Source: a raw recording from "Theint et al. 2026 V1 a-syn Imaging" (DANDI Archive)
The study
Lewy body dementias involve alpha-synuclein aggregates in cortical neurons and impaired visual perception. The authors inject primary visual cortex (V1) of Thy1-jRGECO1a mice with alpha-synuclein pre-formed fibrils, which seed aggregates, or a control solution, and image the awake mice through a cranial window over the following months.

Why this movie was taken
It is one of many recordings of spontaneous or visually evoked activity. Mouse 465, awake and head-fixed, faces a black screen 3 months after injection; the file does not say which injection it got. Two-photon imaging of upper-layer V1; jRGECO1a brightens when neurons and their processes are active, and does not report aggregates. Left: fluorescence. Right: same field, rise above each pixel's 30th percentile in the clip (dF/F, black 0% to white +81%); faint flickering grain is photon noise. Pixels 1.1 µm, each panel about 410 µm across. The clip is 59.6 s, 150 frames 0.4 s apart, each averaging 4 raw frames (10 Hz), from the middle of a 3000-frame recording. Averaging blurs fast events; frames are rigidly aligned and smoothed; motion in depth and bleaching are uncorrected. No stimulus times apply.

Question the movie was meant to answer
What spontaneous activity do V1 neurons show without patterned visual input, and does it depend on alpha-synuclein pathology?

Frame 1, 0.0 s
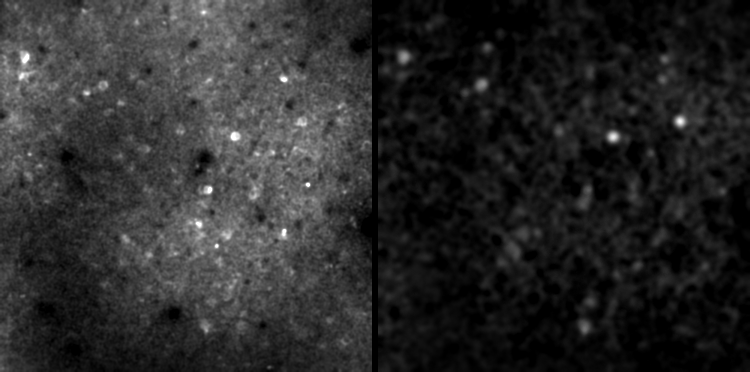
The system is a sheet of upper-layer V1 in an awake mouse, where excitatory pyramidal neurons, the main cells labelled in Thy1 lines, sit in a dense felt of dendrites and axons, the neuropil. When a neuron spikes, voltage-gated channels admit calcium, which binds jRGECO1a and brightens it; pumps and buffers then clear the calcium over hundreds of milliseconds or longer. Inhibition normally keeps this firing sparse, while recurrent inputs and arousal drive it even without patterned visual input. Alpha-synuclein aggregates could disturb that balance through synapses or excitability, but this animal's injection is unknown and aggregates are not visible.

At the start the network is sparsely active. A handful of scattered somata stand clearly above their own baseline: two strongly in the upper half, two more moderately toward the opposite upper side, and a weaker one low in the field. The neuropil between them is only mildly raised, by about 4%, which argues against a strong population-wide burst at this moment. Several cells and small puncta that are bright in raw fluorescence are nearly silent in dF/F, so their brightness is steady, probably from high indicator content, sustained calcium, autofluorescent deposits or indicator held in lysosomes, which is known in Thy1-jRGECO1a mice (PMC6181368). Dark round gaps are probably blood vessels, which lack indicator.

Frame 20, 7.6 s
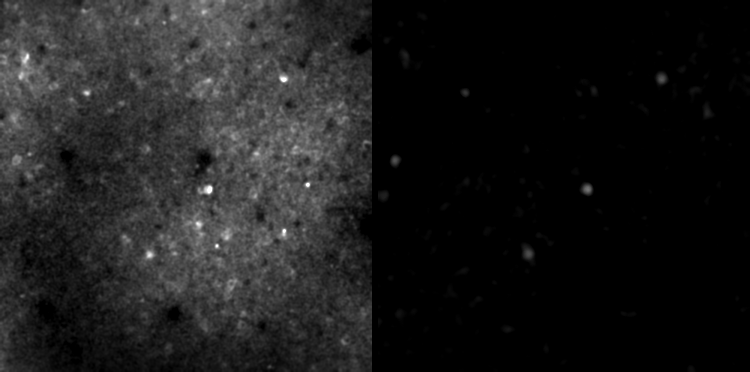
The network alternates between brief, shared rises and near silence, with different neurons joining each time. The strongest cell at the start, near the central vessel, stays high at 0.4 s and reaches baseline by 1.2 s, fitting a short spike burst followed by calcium clearance. From 2.0 s the neuropil brightens broadly, reaching about 13% at 2.4 s with many weakly active somata, probably from synchronous synaptic and axonal input, perhaps linked to arousal. At 2.8 s, as it begins to ease, one upper-field and one lower-flank neuron fire very strongly. By 4.0 s activity is mostly confined to the lower half, where three other neurons fire strongly. After near silence, a second diffuse rise reaches about 11% at 6.8 s, nearly matching the first, with two strong cells toward one side margin; it is gone by now.

The few cells raised now include some of the steadily bright ones, such as the one beside the central vessel. Bright cells in distant parts of the field sharpen together as the neuropil falls silent, which fits a small depth shift into focus better than simultaneous firing.

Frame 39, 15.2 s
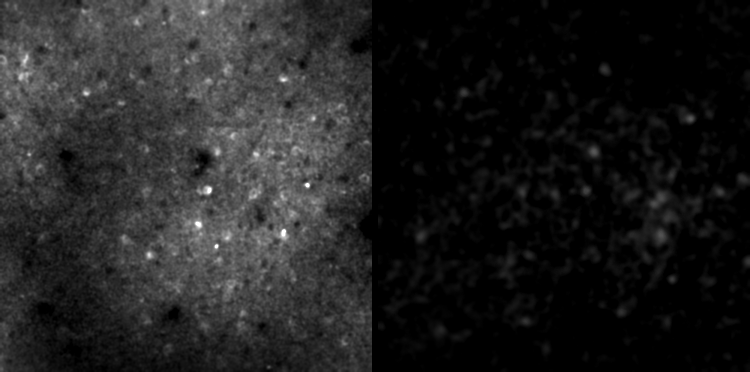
The network stays in a lull to about 11 s, then shows weak shared rises of only 3-5%, near 12.0 s and from 12.8 to 14.0 s. During the lull a few neurons take turns: one low in the field at 8.8 s, an upper-field neuron that fires strongly at 9.2 s and fades within 0.8 s, and scattered cells at 10.0 s. This is sparse firing with little common drive.

At 12.8 s the neuropil rises mainly in the lower half, and by 14.0 s the weak signal is even across the field and strongest around the centre. It has gone by 14.4 s, and only a faint patchy band is present now. These samples do not establish a travelling wave. Different somata stand out at each step, so shared input, perhaps arousal-linked, seems to bring only a few cells at a time to firing.

Several steadily bright cells, including the one beside the central vessel, dim from 11.6 s and stay dim through the silent moment at 12.4 s as well as the rises, then sharpen together at 14.4 s. The tissue therefore probably shifts in depth here, but not in step with the neuropil. The upper-field neuron stands out again at 11.6 s in this same depth range, so focus partly determines when it is seen.

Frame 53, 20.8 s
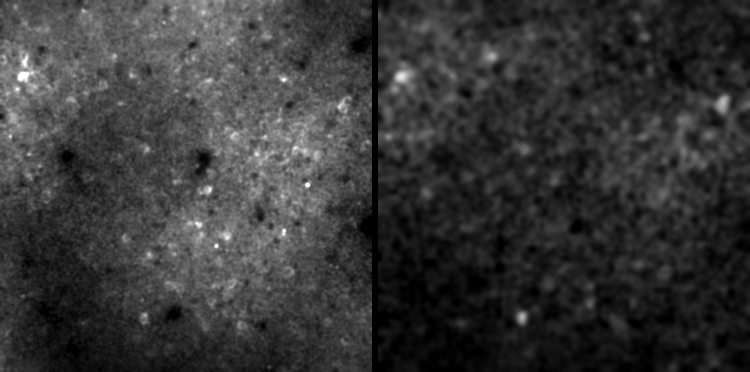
The network stays mostly in a lull, interrupted by one strong neuron and one brief shared rise, before a field-wide surge at the end. One steadily bright neuron below the central vessel starts to rise at 16.4 s, becomes the strongest cell in the field at 16.8 s and then declines over about 1 s, a course that fits a spike burst and calcium clearance. The cell beside the vessel and other steadily bright cells also sharpen at 16.8 s, so focus may add a little, but they dim again by 17.2 s while this neuron is still strongly raised. At 18.4 s the neuropil rises across the field by about 7% for a single sample, and by 19.2 s the field is at its quietest.

At 19.6 s neurons near both upper margins fire, one very strongly, and by 20.0 s an upper-field neuron between them is the strongest. By 20.8 s the neuropil brightens across the whole field, most in the upper half, the marginal neurons are high again and a new low soma joins. Synchronous axonal and dendritic calcium, perhaps with arousal or movement, probably produces this. Selected neurons thus fire about a second ahead of the surge, which could mean that rising drive recruits local groups first, or be coincidence.

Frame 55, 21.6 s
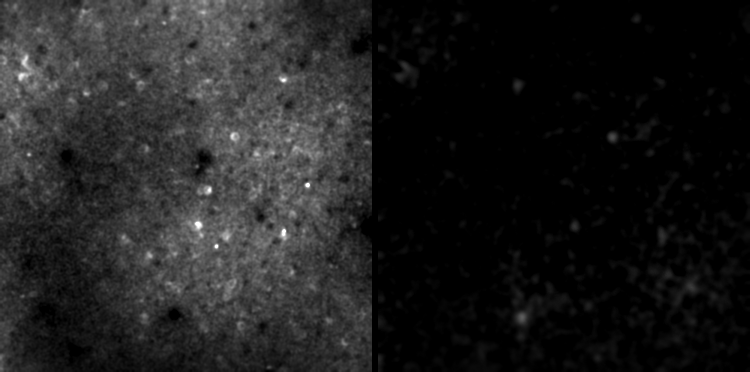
The shared active phase collapses within 0.8 s, and the firing moves between cells as it ends. By 21.2 s the neurons near both upper margins have dropped sharply, one almost to baseline. Meanwhile the low soma peaks, and new cells join beyond the central vessel and in the lower flank. The neuropil is still raised by about 10%, now more in the lower flank than in the upper half. Shared drive therefore seems to engage different neurons in quick succession rather than hold one group active.

By 21.6 s almost the whole neuropil is at baseline. Only the low soma, a few weak cells and a lower-flank patch remain slightly raised, probably residual calcium after firing stopped.

So abrupt a field-wide loss is compatible with calcium clearance alone, because jRGECO1a signals in Thy1 mice halve in about 0.11-0.18 s after activity ends (PMC6181368). The steadily bright cells beside and below the central vessel become clearer in raw fluorescence at the same time, so a small depth shift may accompany the collapse without being needed to explain it.

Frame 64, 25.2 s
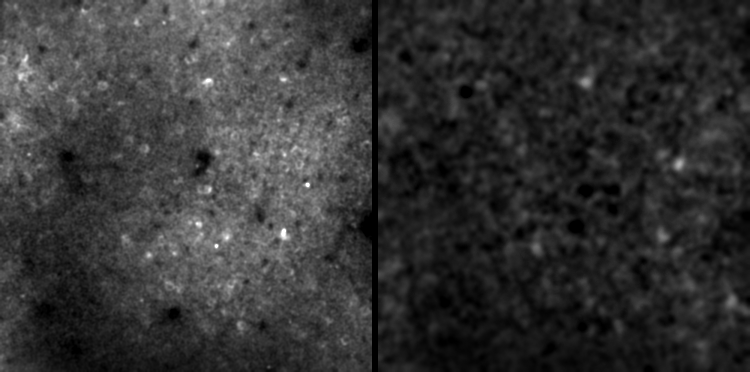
The network passes from a lull with neurons firing one after another into a weak, shared active phase. Through 23.2 s the neuropil stays near baseline. A low neuron fires around 22.4 s and fades within 0.8 s, then an upper-field neuron rises sharply at 23.2 s, with its soma also brightening in raw fluorescence. Such isolated, fast rises against a quiet background fit local spike bursts better than common drive.

By 24.0 s the neuropil is mildly raised across much of the field and several somata join, including one beyond the central vessel. The rise eases at 24.4 s, while at 24.8 s one neuron near the upper margin and one low in the field stand out, then it broadens to about 10% by 25.2 s as a flank soma strengthens. The upper-field neuron is raised again, perhaps from renewed firing.

Synchronous synaptic and axonal input probably produces the rise. The steadily bright cells beside and below the central vessel appear as dark spots in dF/F at 25.2 s, but the vessel cell had already dimmed during the quiet around 23 s and is no dimmer now. Tissue displacement therefore preceded the shared rise rather than appearing with it, and it mainly affects which somata look bright.

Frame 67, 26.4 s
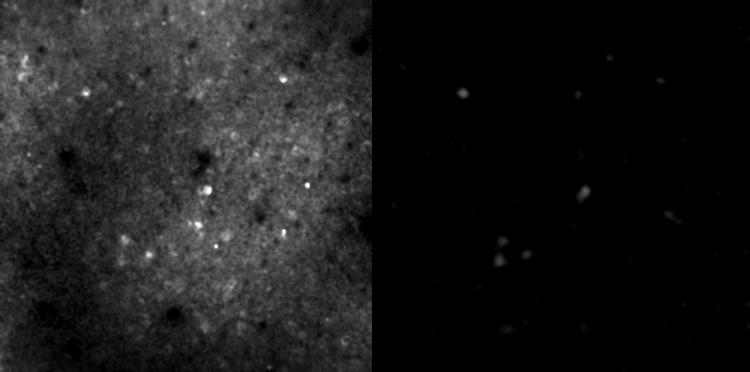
The shared active phase ends within 0.8 s, and a shift in tissue depth probably exaggerates this. The neuropil stays raised across the field at 25.6 s, drops to baseline in the upper field but lingers low at 26.0 s, and is silent almost everywhere now. Successive flank somata stand out, with a different one brightest at 25.2, 25.6 and 26.0 s, the last together with the cell beside the central vessel and a low soma. Brief bursts in different neurons could explain this, as could cells passing through the focal plane.

The depth reading gains support: the cell beside the vessel and one in the upper flank, both dark spots in dF/F at 25.2 s, are now bright and compact in raw fluorescence, while several ring-shaped somata have disappeared. Their present "activity", and that of the small lower cluster, therefore need not be firing. The upper-field neuron's renewed firing, suggested earlier, is also less certain, because its bright soma vanishes during this same change.

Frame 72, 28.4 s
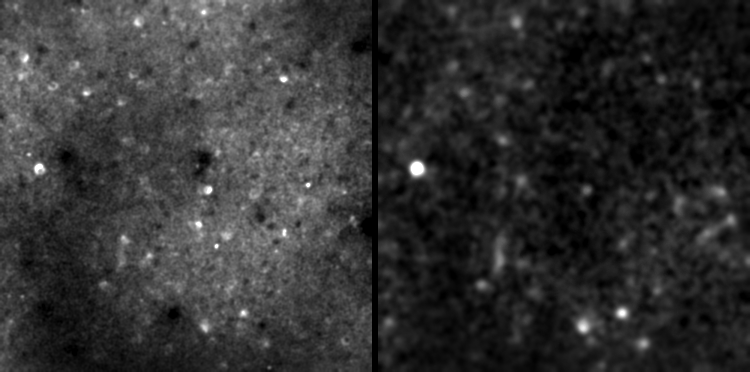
The network passes through a brief lull and then repeats an earlier pattern: selected neurons fire as a weak, field-wide rise builds. Until 27.6 s only faint somata and a transient neuropil patch in one flank appear. By 28.0 s, a neuron near the opposite margin and two low somata brighten. Now the margin neuron is the strongest cell in the field, one low soma has strengthened, and another has joined beside it. The margin neuron's soma also emerges in raw fluorescence and keeps rising over 0.8 s, fitting a spike burst with calcium accumulating.

The neuropil rise is diffuse, and elongated signals in the lower field and far flank are probably dendrites lying in the imaging plane. Axonal and synaptic input probably contributes. Displacement remains possible, since some upper ring-shaped somata reappear and one steadily bright lower cell dims. However, the cells beside and below the central vessel stay compact, so a depth shift explains this rise less well than the last one.

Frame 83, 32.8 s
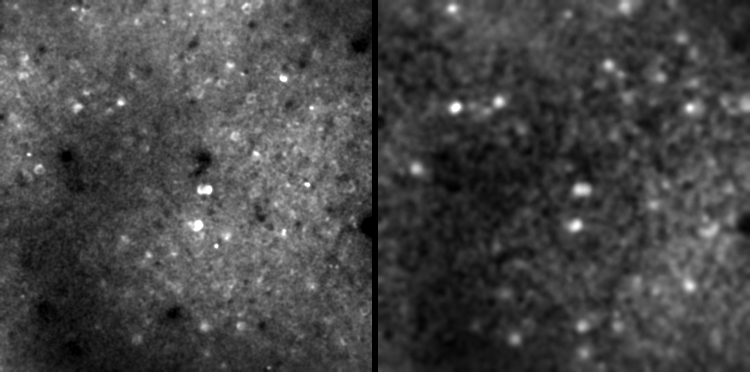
The network flickers between weak rises and near silence, then builds a broad shared rise. The margin neuron fades smoothly over 0.8 s and, with the two strongest low somata, no longer stands out by 29.2 s, although the neuropil is still raised by about 9% then. Its fast rise and graded fall fit a spike burst followed by calcium clearance. At 30.4 s almost the whole field is silent. A different low neuron stays raised from 30.0 to 31.2 s, across that silence, fitting local firing independent of common drive.

In one upper flank a neuron begins to rise at 28.8 s and becomes one of the strongest cells from 30.0 s, brightening again and again through 32.8 s, probably from repeated bursts. By 32.0 s puncta aligned with it brighten too, probably a dendrite or axon lying in the plane, or small neighbouring somata.

The neuropil climbs from about 4% at 31.6 s to 18% now, most in the lower flank, probably from synchronous synaptic and axonal input. This time the cells beside and below the central vessel brighten too, so they may be firing. A thin dark line, probably a small vessel, becomes clearer beside the lower-flank rise, so a displacement may contribute to the pattern there.

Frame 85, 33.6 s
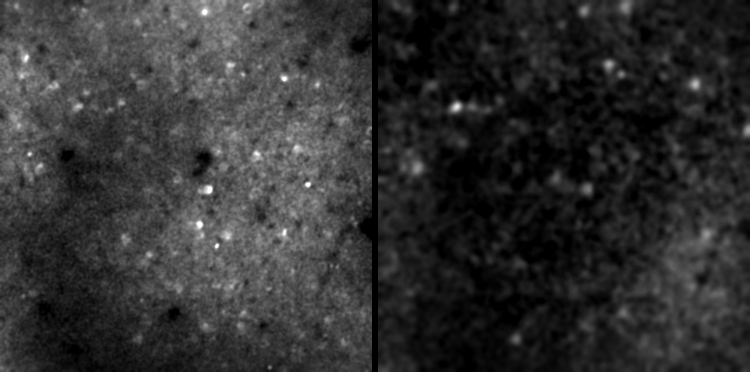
The shared active phase dips over 0.8 s without ending. The neuropil falls from about 18% to 13% at 33.2 s and 8% now, and it remains highest in the lower flank, at about twice the level elsewhere. Many somata dim with it. Synaptic and axonal drive may persist longer in the lower flank, or calcium may simply be clearing from a stronger rise.

One upper-flank neuron brightens further at 33.2 s as its close neighbour fades, fitting its own spike burst rather than common drive. Both then fall, leaving a faint line of signal between them, probably the dendrite or axon noted earlier.

The second body beside the vessel cell also dims in steps from 32.8 s, while the vessel cell itself and other steadily bright cells stay sharp and the thin dark line remains visible. Little depth change is therefore evident, and fading calcium explains this dip better than a focal shift.

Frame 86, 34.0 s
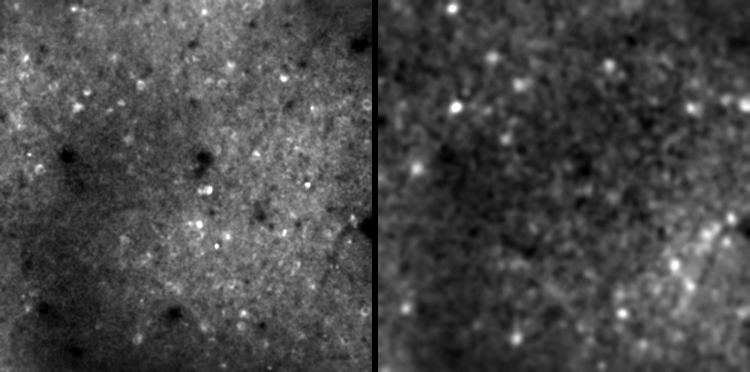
The network returns to a shared rise within 0.4 s, from about 8% to 19%, and most strongly in the lower flank, where the neuropil had stayed raised. A chain of somata or large processes brightens there beside the thin dark line, probably a small vessel, leading from the dark gap at the flank margin. A low soma and several upper-field cells also rise, one near the upper margin from near baseline. Persistent local synaptic drive, now recruiting neurons to spike, could explain the lower-flank pattern.

The dark line was already present at 33.6 s, the cells beside and below the central vessel stay sharp, and the vessel cell's second body brightens only about as much as its surroundings. A focal shift is therefore not needed for this rise, although individual ring-shaped somata may still owe some clarity to small movements.

This makes 33.6 s a brief dip within one continuing active phase, with renewed drive arriving before the calcium had fully cleared.

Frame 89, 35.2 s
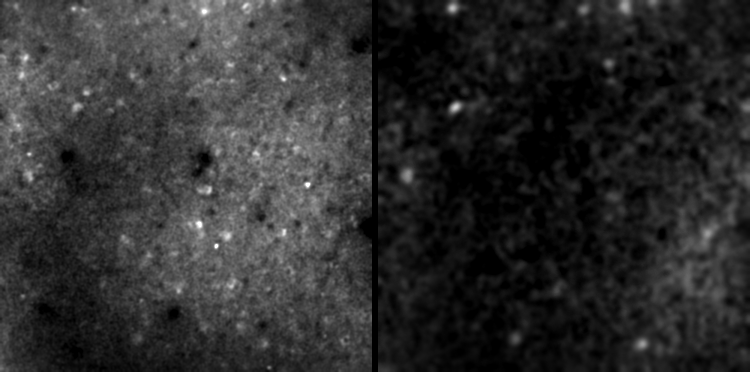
The shared active phase winds down over 1.2 s, in two steps. From 34.0 to 34.8 s the neuropil declines gradually, from about 19% to 13%, while individual neurons change over. The lower members of the lower-flank chain fade by 34.4 s, although the process or soma nearest the dark gap stays raised, and a low neuron brightens sharply. One upper-flank neuron holds strong activity to 34.8 s as the neuropil around it falls, fitting repeated spiking beyond the common drive.

By 35.2 s the neuropil has halved again, to about 6%, leaving fading somata and a lower-flank signal that is still clearly above the rest. The upper-flank neuron weakens while its soma remains visible in raw fluorescence, so calcium clearance is likely there. The cell beside the vessel softens into a ring at this step, which suggests a small depth shift, but the thin dark line persists and the neuropil fall is no faster than jRGECO1a decay allows.

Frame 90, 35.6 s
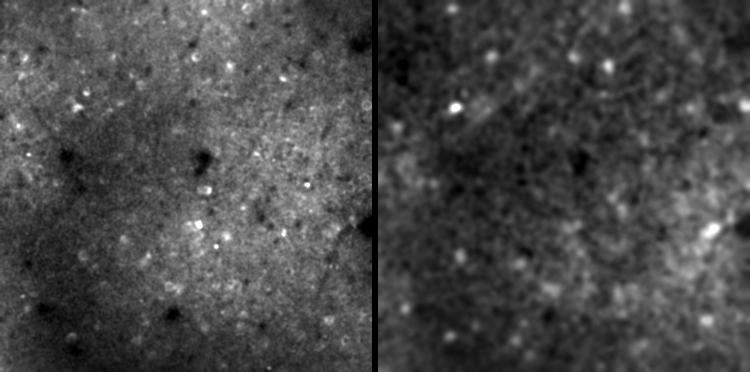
The network returns to a shared rise within 0.4 s, from about 6% to 18%, so the wind-down at 35.2 s was not the end of the active phase. The neuropil brightens across most of the field, again most in the lower flank, where the soma or process nearest the dark gap rises sharply. The upper-flank neuron strengthens and several upper-field somata join, while two cells near the upper margin and one low neuron fade against the trend. Renewed synaptic drive, with different neurons spiking, could explain this.

The thin dark line and the vessel cell's second body look the same at 35.2 and 35.6 s, and the vessel cell sharpens only slightly, so depth probably changed little between them. The opposite changes in individual cells are then better read as a change in which neurons fire. The dip at 35.2 s, like the one at 33.6 s, is a short gap in shared drive during which calcium partly cleared.

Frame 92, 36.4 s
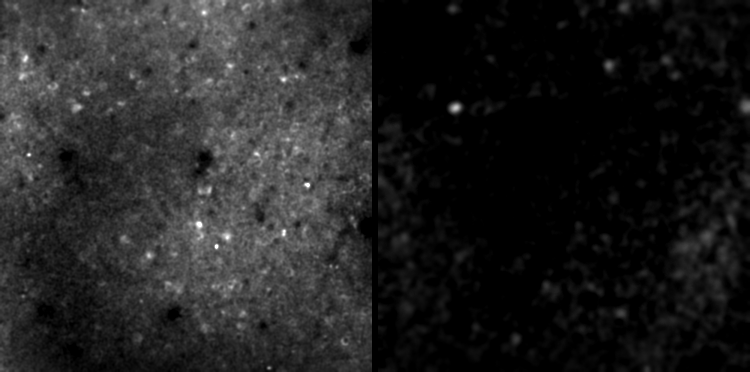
The shared active phase weakens and then drops away over 0.8 s. By 36.0 s the neuropil has eased across the field and the lower-flank soma or process beside the dark gap is still strong. Two low neurons instead brighten sharply, a third low neuron fades to baseline, and a neuron at the margin opposite the upper-flank cell strengthens. Depth had probably changed little, so this turnover is good evidence of different neurons spiking as common drive declines.

Now most of the field is at baseline and the two low neurons have nearly vanished. A fall this fast is within reach of calcium clearance once firing stops, since jRGECO1a signals halve in under 0.2 s in Thy1 mice (PMC6181368). The cell beside the vessel softens, as at 35.2 s, so a small depth shift probably coincides, although the thin dark line is still present. The upper-flank and margin neurons stay raised, fitting residual calcium or continued spiking, and the lower-flank neuropil keeps a weak signal. Shared drive has fallen lower than in either earlier dip, which makes a real pause likely.

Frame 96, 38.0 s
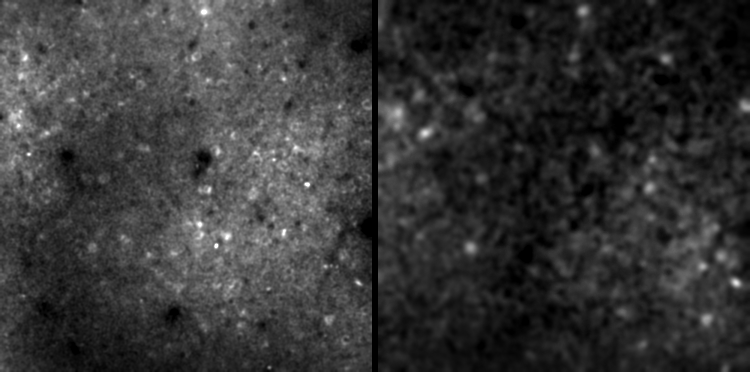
The network falls into a lull of about 0.8 s, then rebuilds into a broad shared rise. By 36.8 s almost every cell is at baseline; the upper-flank neuron, the most persistently active cell of the preceding seconds, fades over about 1 s as its calcium clears. The lower-flank neuropil keeps only a trace of signal, fitting weak local drive, though a lasting focus offset there could look the same.

The rise begins faintly in both flanks at 37.2-37.6 s, as a soma beyond the central vessel brightens, and now covers most of the field at about 10%. New somata join in the flank opposite the lower-flank chain and along the chain itself, where a body near the margin is strongest. Shared synaptic drive recruiting flank circuits first is plausible.

The cell beside the vessel, its second body and the thin dark line keep nearly the same appearance throughout, so depth was probably stable and this rise is better evidence of a neural change. The upper-flank neuron's soma is hard to see in raw fluorescence now, as expected for a quiet cell with little calcium, although loss of focus cannot be excluded.

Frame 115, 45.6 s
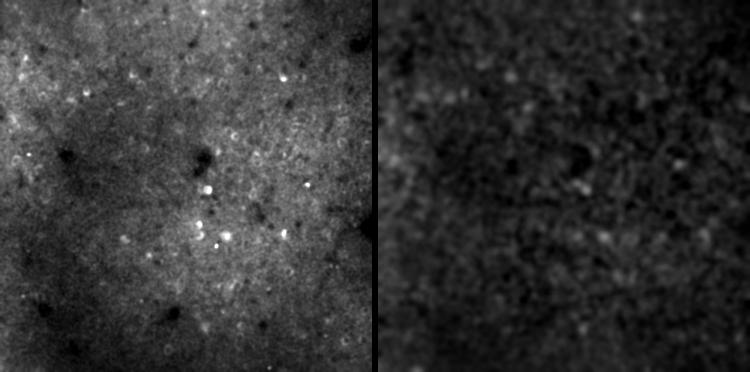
The network remains in a raised state for most of this interval, with brief dips near 39.2 and 42.8 s rather than a return to silence. The neuropil holds about 12% to 38.8 s, falls to about 5%, rebuilds to 12-15% from 40.4 to 42.4 s, dips again, then climbs to a new field-wide peak of about 16% at 45.2 s before easing to 10% now. Repeated shared synaptic input fits this, although a slow upward drift of the baseline would also lift the troughs.

One lower-flank neuron fires twice: it is the strongest cell at 38.8 s, declines, then peaks again at 40.4 s. Its ring-shaped soma stays visible between the peaks and its brightness does not follow the focus of other cells, so two spike bursts are likely. A neuron next to the central vessel is strongest between them, at 39.6 s. By 41.6 s other cells take over: one nearer the dark gap and a cluster above it. At 43.2-43.6 s a neuron on the opposite, lower side and one at the far margin strengthen over a raised neuropil.

The lower-flank neuropil is clearly above the rest until about 43 s, after which the difference shrinks and the activity becomes even across the field. At 45.2 s a body just below the steadily bright cell is the strongest.

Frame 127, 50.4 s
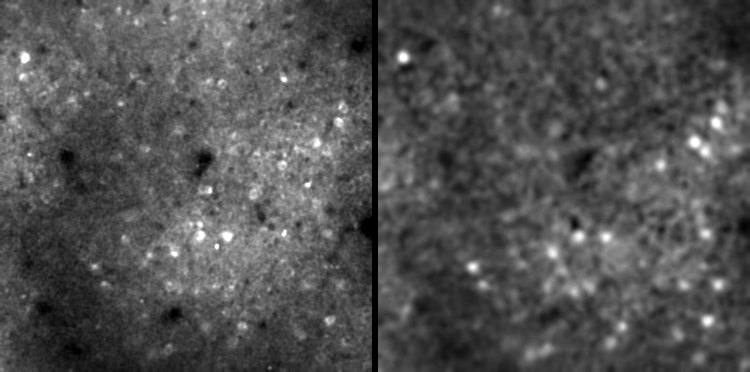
The network stays mildly active until 47.6 s, passes through two short lulls, then surges into the strongest shared phase so far. The neuropil holds 7-11% from 46.0 to 47.6 s, most in the lower flank at 47.2 s, and drops to near silence at 48.0-48.4 s. Several scattered somata stand out there. One low in the field, already active at 47.2 s, strengthens as the neuropil falls, and another shows a short process, probably a proximal dendrite. Both weaken by 48.8 s, fitting spike bursts independent of common drive. A steadily bright upper-field cell also stands out at 48.0 s, but bright cells across the field sharpen together then, so focus probably explains that one.

After another quiet sample at 49.2 s, the neuropil rises through 7% and 15% to about 23% now, almost everywhere. Many somata join above the dark gap and across the lower field. Two strong cells, near opposite upper margins, also fired at 46.4 s during weaker shared activity, so separate phases can re-recruit the same neurons. The stepwise build over 1.2 s fits summing shared drive.

The steadily bright cell below the vessel becomes a dark spot while its close neighbour brightens, so a depth shift probably changes individual cells, but it would not easily raise the whole neuropil.

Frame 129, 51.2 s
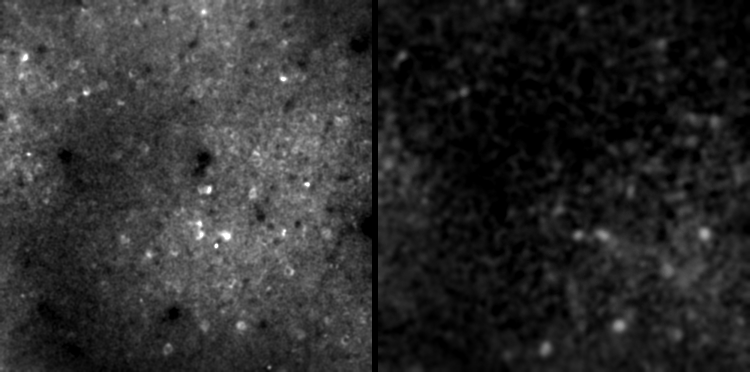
The shared active phase collapses in two steps, with active cells changing over before the common signal disappears. By 50.8 s the neuropil has eased only slightly, but the neuron at one upper margin and the cluster above the dark gap have dropped sharply, while another upper-field cell and a low soma brighten. The lower-flank soma near the gap stays strong. Short bursts in different neurons during continuing shared input could explain this. The dark spot below the central vessel persists, arguing against a large return in depth, but several low somata also vanish in raw fluorescence, so a small focal change is possible.

Now the neuropil has fallen from about 20% to 6%, and it stays near twice that in the lower flank. A loss of this size in 0.4 s is no faster than jRGECO1a decay after firing stops, so an end of shared drive is enough to explain it. The dark spot is gone and the steadily bright cell there is visible again, so tissue probably also moved slightly toward its usual depth. The lower-flank soma, two low somata and the bright pair below the vessel stay weakly raised, fitting residual calcium or some continued spiking.

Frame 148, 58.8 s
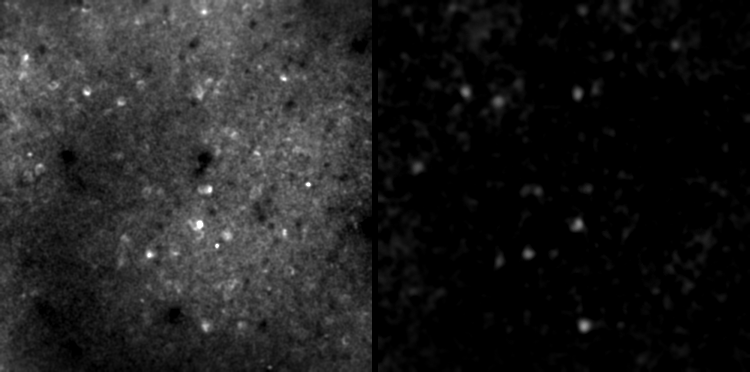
The network dips for about 1 s, re-enters a broad active phase by 52.4 s, holds it with one brief dip at 54.4 s to 55.2 s, then falls silent by 55.6 s. The neuropil is at 11-14% while the leading neuron changes almost every sample, fitting shared synaptic drive that brings different cells to spike. At 52.4 s a lower-flank neuron fires very strongly; its ring was already visible before, so a spike burst is likelier than entry into focus. A neuron beyond the central vessel joins it at 52.8 s, the steadily bright cell below the vessel leads at 53.2 s, a neuron near the upper margin at 53.6 s, and at 54.0 s several separate neurons are strong together. A flank neuron among them is still raised at 55.2 s.

The final drop removes about three quarters of the neuropil signal in 0.4 s, as expected if shared drive stops and calcium clears. A single field-wide rise of about 10% interrupts the quiet at 57.2 s with few strong somata, probably a brief synaptic volley. At 58.0 s an upper-field neuron and a low soma fire strongly.

The scattered somata standing out now are partly a focus effect: steadily bright cells across the field sharpen together after 58.0 s, as the upper-field neuron disappears.

